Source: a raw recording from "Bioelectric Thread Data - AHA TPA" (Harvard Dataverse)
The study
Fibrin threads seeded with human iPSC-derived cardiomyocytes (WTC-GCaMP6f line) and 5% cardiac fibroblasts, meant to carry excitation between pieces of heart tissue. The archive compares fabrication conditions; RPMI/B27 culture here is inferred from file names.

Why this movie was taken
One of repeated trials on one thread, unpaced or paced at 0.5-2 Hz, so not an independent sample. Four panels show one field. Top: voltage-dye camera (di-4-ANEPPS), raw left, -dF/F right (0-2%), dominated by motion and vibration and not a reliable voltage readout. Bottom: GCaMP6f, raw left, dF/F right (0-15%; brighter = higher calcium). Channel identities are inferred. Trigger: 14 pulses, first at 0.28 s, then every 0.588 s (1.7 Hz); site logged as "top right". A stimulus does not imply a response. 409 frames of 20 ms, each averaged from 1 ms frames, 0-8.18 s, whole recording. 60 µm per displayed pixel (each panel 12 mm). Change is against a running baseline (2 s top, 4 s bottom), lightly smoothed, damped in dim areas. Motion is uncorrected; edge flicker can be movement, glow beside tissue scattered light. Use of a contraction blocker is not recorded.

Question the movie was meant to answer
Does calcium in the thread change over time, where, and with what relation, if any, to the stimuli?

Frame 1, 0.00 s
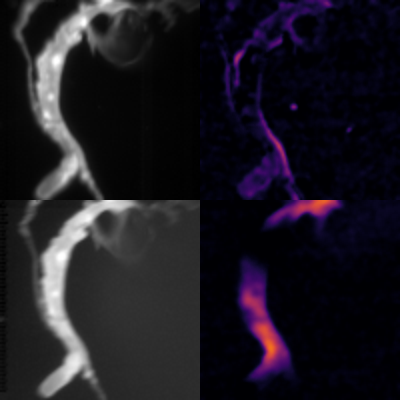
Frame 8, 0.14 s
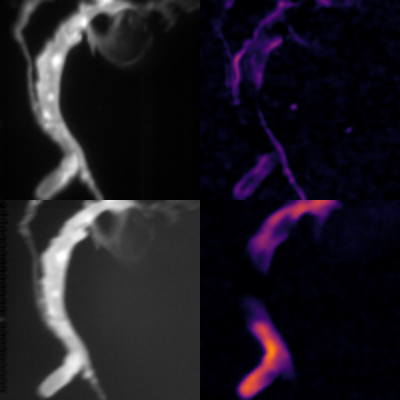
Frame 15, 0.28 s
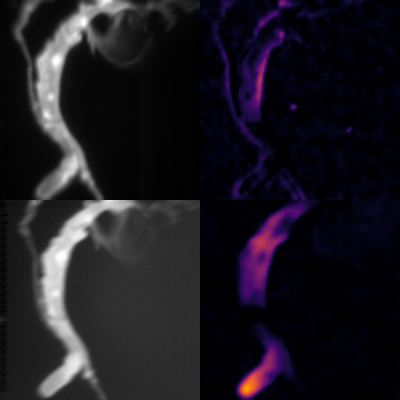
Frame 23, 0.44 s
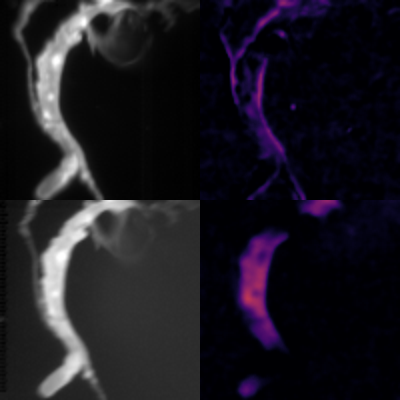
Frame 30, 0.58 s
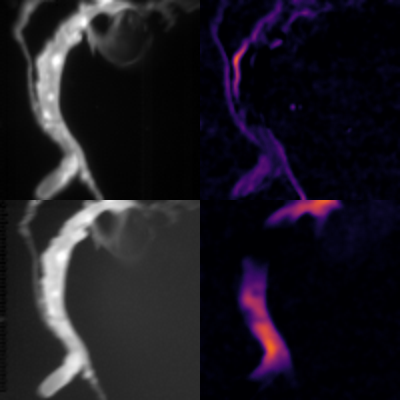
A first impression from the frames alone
A fixed step where every calcium front pauses, coinciding with a step in transient size. Seen: on every beat the front stalls briefly at this site, slips past first along the inner margin, and then the next millimetre rises almost together. The receding tail hesitates at the same place. A faint slanted boundary shows there in dF/F (0.44, 1.62, 2.79, 5.13 s), and transients just below it peak higher than those above (1.16, 1.74, 5.85 s). The low-calcium interval is about as long here as elsewhere, so short recovery alone does not single the site out. Established: propagation across a poorly coupled junction or an abrupt change in tissue load shows a delay followed by near-synchronous activation beyond it. Inference: two tissue segments with different cell content or calcium handling meet here through a narrow coupling path, perhaps a fold, a fusion line or a cell-poor fibrin gap. The shared location of the delay and the amplitude step is the new point. For a bridging thread, this would be the likeliest place for conduction block.

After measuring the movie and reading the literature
A fixed weak link in a heart-muscle thread
In one thread of lab-grown human heart muscle, all 45 paced calcium waves that could be followed slowed at the same spot about 2 mm above the fork before the next stretch lit up almost at once, and one unpaced wave waited there for about a third of a second, as though two pieces of tissue were poorly joined.

Heart muscle conducts smoothly only where its cells are well joined. What could not be tested comes first: there is no usable voltage signal, no staining and no pacing from the other end, so the cause of what follows is inferred, and it concerns one thread.

What is seen is firm. In 45 of 45 paced beats followed along the centre of the thread, in four movies, the slowest 0.6 mm step lies about 2 mm above the fork, and the next 0.6 mm is faster than tissue upstream. In 016 the site takes 71±3 ms, its upstream neighbours 34-42 ms and the two steps beyond 12-13 ms. Raw fluorescence and three thresholds agree. Tissue motion in the other camera is negligible, and a synthetic constant-speed wave put through the same pixels, frames and blur does not reproduce the step. The falling phase is held up too, and the low-calcium interval is ordinary.

The inner margin leads by more than 40 ms at the site. At 1.2-1.3 Hz it shows little extra delay: the site is its slowest step in only 5 of 19 beats.

Transients are 1.45 times larger below the site, in absolute signal too. That coincidence is real in six of six movies, but steps as large occur elsewhere without a comparable delay, so it is weak evidence for two different tissues.

The unpaced beats are single events. In 000 a wave from above dwindles toward the site, and the tissue below fires 356 ms later, with no early line at either margin. In 003 the beat starts beside the site and crosses in 66 ms.

A poorly coupled junction, perhaps an overlap joined mainly on its inner side, explains this best. A simulation of sparsely linked strands gives the same long delay and near-simultaneous second strand (PMC6131618); what remains new is a measured instance in a human cardiomyocyte thread. A myofibroblast patch could contribute (PMC10920281). An overlap seen from above could itself make part of the paced step.

Evidence against a strong reading: the fast stretch repays the delay, so crossing the region takes no longer than an equal length above (128 against 149 ms). No gap is visible. Delay is longer at 1.7 Hz than at 1.2-1.3 Hz, but it also falls from about 105 to 77 ms within 015 at constant rate and is longest without pacing, so rate and session history cannot be separated. Conduction was not seen to fail; calling this the likeliest place for block is untested.

The record does not mention it, and no source paper was found.

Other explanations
1. Lap joint seen from above (two overlapping strands, the camera changing from one to the other): about 35%, a subtype of the best explanation. A two-layer projection could produce part of the paced step; no net added time and lateral isochrones favour it. It cannot alone give 000's 356 ms.
2. Myofibroblast-rich patch loading or bridging the site: about 15%, overlapping with poor coupling. PMC10920281 shows local slowing over a myofibroblast spot. Not testable without staining.
3. Load mismatch at a calibre change with normal coupling: about 10%. The thread narrows downstream, which should ease downward conduction (inference).
4. Local calcium-handling change without electrical delay: about 7%. Against: the 20% onset delay is at least as large as the 50% delay.
5. Motion, blur, frame averaging, baseline or edge artefact: under 3%.
6. For 000 only, the lower segment firing on its own or by stretch: about 15%. One event cannot exclude it; the lower front starting at the site after more than 6 s of silence makes coincidence unlikely.

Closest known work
Nearest: PMC6131618 (opened), simulated parallel atrial strands with sparse side-to-side links. Same: activation delay up to about 100 ms, then virtually simultaneous activation of the second strand. Differs: simulation, atrial, voltage. What is left as new: a measured instance of that pattern in one human cardiomyocyte thread.
PMC10920281 (opened): rat monolayer with a myofibroblast spot. Same: local fixed slowing. Differs: known cause, 2D, no amplitude step in the passages read.
PMC12477673 (opened): engineered human tissue in rabbit heart, coupling delay 89±50 ms. Same: long delay at a weak interface. Differs: intermittent, host-graft, field effect proposed.
PMC6004416 (opened): stem-cell cardiomyocytes on fibrin microthreads, 3.7 cm/s at day 7 and 24 cm/s at day 21. Same: kind of construct and calcium method. Differs: mean velocity from 2-3 regions; no local delay in the passages read.
PMC4217357 (opened): review of source-sink mismatch and discontinuous conduction; general principle.

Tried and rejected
Motion: local registration in seven windows found ≤0.04 px in 016 and ≤0.08 px in 003 in the non-calcium camera; up to about 0.5 px apparent in the GCaMP camera of 016 is attributed to the passing calcium pattern, not proven. Blur or amplitude-step bias: synthetic uniform wave fails to reproduce it. Clipping: elsewhere only. Dim resting signal as cause of the amplitude step: rejected. Short recovery at the site: rejected. Amplitude step as a unique marker: rejected. Rate dependence: not accepted. Thin inner strip beyond the site in 000 as a conducting strand: not relied on, 2-4% signal that could be scatter or edge movement, and the inner line waits 338 ms too.

